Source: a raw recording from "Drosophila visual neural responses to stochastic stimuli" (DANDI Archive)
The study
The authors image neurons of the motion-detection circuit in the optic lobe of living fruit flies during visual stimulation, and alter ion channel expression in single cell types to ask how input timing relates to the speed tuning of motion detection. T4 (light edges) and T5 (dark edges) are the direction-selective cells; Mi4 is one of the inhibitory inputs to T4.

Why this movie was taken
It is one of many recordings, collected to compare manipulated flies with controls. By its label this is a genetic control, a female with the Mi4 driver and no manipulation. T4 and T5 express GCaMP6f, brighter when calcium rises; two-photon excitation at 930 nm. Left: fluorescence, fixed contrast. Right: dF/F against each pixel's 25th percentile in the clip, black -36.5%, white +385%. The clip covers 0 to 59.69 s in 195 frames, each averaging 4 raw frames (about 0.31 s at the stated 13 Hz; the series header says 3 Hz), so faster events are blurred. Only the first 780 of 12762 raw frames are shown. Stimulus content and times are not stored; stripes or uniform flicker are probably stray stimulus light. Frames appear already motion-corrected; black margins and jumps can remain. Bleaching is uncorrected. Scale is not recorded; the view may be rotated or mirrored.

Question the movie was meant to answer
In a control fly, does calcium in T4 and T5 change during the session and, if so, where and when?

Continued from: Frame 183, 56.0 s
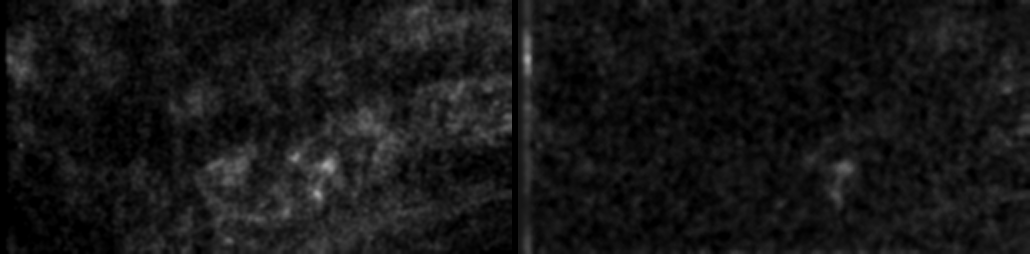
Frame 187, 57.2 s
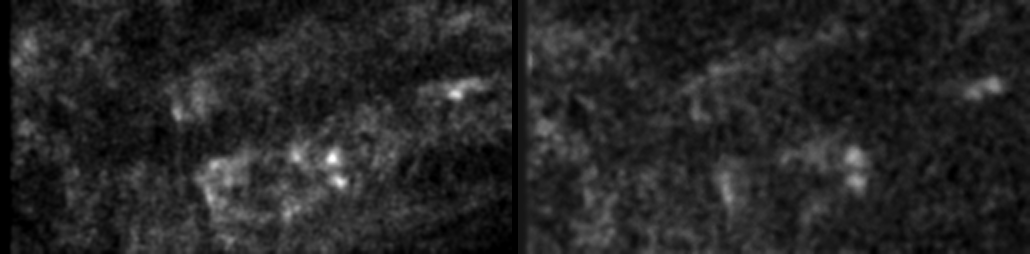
Calcium entry strengthens in the small lower-band arbor, shifts to an adjoining branch and then starts to clear. The process that was weakly active at 56.0 s becomes two linked swellings by 56.3 s, when the oblique strand beyond the dark gap also lights, about as long after its 32.0 s rise as that rise followed the events near 8 s. By 56.6 s the upper swelling and a new bead beside the lower one are near the top of the dF/F scale, while the original lower bead fades. Continuing synaptic drive has probably recruited a neighbouring neurite or branch. Both bright beads then dim in place by 57.2 s, consistent with weakening input and calcium removal.

As they dim, a strip near the lower band's outer end, faint at 56.9 s, becomes raised, again favouring locally timed drive. The weaker, diffuse rises along the upper band, at the lower band's inner end and beyond it are less secure: from 56.3 to 57.2 s even the darkest tissue brightens, much as near 8 and 32 s, so stray stimulus light probably explains much of them, while the tissue hardly moves. This third step in brightness, again with new local activity, strengthens the case that some of these events are visual.

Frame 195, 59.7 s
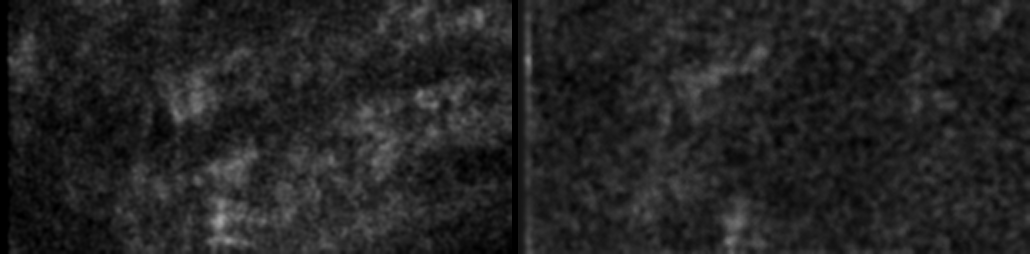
The T4/T5 population ends the clip in another lull as calcium clears from the last strongly active processes. The outer-end strip loses most of its rise within one 0.3 s step, and the two lower-band beads brighten and sharpen again at 57.5 s. The tissue jumps sideways in that same step, so neither change alone shows that drive ended or was renewed. The beads then fade in place, weak by 58.5 s and gone by 58.8 s, as expected when input stops and pumps remove calcium.

Beads at the lower margin, below the lower band's inner end, are raised from about 57.5 to 58.8 s, vanish at 59.4 s and partly return at 59.7 s. Their persistence while the tissue settles favours weak input, although movement may shape their start. The faint strip in the upper band is less certain.

Over the minute, this control's T4/T5 calcium changed repeatedly in brief, local events separated by lulls. Several groups recurred about 24 s apart, in step with the field-wide glow, so part of the activity is probably visually driven; without stimulus times the rest could be visual or spontaneous.

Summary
T4 and T5 compare light-edge and dark-edge signals from neighbouring points in the fly's view. Known work shows that faster, slower and inhibitory inputs, including Mi4 for T4, make each cell depolarise to a preferred direction [PMC7069908]; calcium then enters and supports transmitter release. Here GCaMP6f reports that calcium in small groups of processes amid mostly quiet neuropil.

Activity came in waves. Beaded groups switched on within 0.3 s, peaked around 0.9 s, partly recovered by 1.8 s and rose again, more briefly, at 2.2 s. A third wave built from 5.5 s and passed between neighbouring arbors until about 9 s, partly during brain movement. Plateaus ended together near 11 s, and after a flare at 12.3 s little was active until 17 s. Later events came near 17.5–20, 22–27, 30.5–33, 37–38.5, 41.5–45, 48.5–51.5, 53.5–55.5 and 56–58.5 s, separated by lulls. Slower field-wide changes, bright at about 9–21 and 36–46 s and dim near 28–31 and 52–56 s, add nearly the same amount to bright and dark tissue and follow a similar course in four other recordings without channel manipulation, so they are probably stray stimulus light rather than calcium.

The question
Yes: T4/T5 calcium changes repeatedly and locally. At 0.0 s most tissue is near baseline. At 6.8 s the cluster beyond the bands' inner ends, the upper band's inner end, the lower band's outer end and a lower-margin process are strongly raised. By 11.7 s these have largely cleared, and at 32.9 s another set is active, including the strand beyond the dark gap, the paired strands and the bands' outer process. At 59.7 s only weak rises remain. Part of this is probably visual: several groups recur about 24.3 s apart, matching the spacing of the stray-light steps near 8, 32 and 57 s. The opening burst and the 19.4 s beads did not clearly recur, so they could be visual or spontaneous. T4 cannot be separated from T5, layers are unidentified, and one control clip cannot show an effect of manipulation.

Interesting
1. Some sites are active repeatedly: the field edge at 22–23, 25–27, 42 and 48–50 s, the strand beyond the gap at 0.3–2, 32–33 and 56–57 s, and the paired strands or ring at 8–11, 32.5–34 and 41.5–45 s. The active pattern at 25.8 s nearly returns at 50.2 s, and that at 8.6 s partly returns at 32.9 s. The same cells may receive matching input each time. Recurrence of sites is fairly certain, cell identity and stimulus are not. Aligning stimulus times and mapping receptive fields would test this.

2. Neighbouring groups hand over activity within about 0.3–0.6 s, as at 7.1–7.7 s. A moving feature could be crossing successive receptive fields, or different subtypes could be taking turns. The handover is clear, its cause a guess. Edges moved at several speeds, with layer markers and faster imaging, should shift the delays predictably if motion causes it.

3. The cluster's calcium rise at 8.0–8.6 s accompanies brain movement and a stray-light step. Behaviour might modulate these cells, but the paired strands, cluster and outer process rose together again at 32.3–32.9 s, after a light step and without comparable movement, which favours a visual cause. Tracking walking in darkness, with a calcium-insensitive second fluorophore and volumetric imaging, would separate modulation from motion.

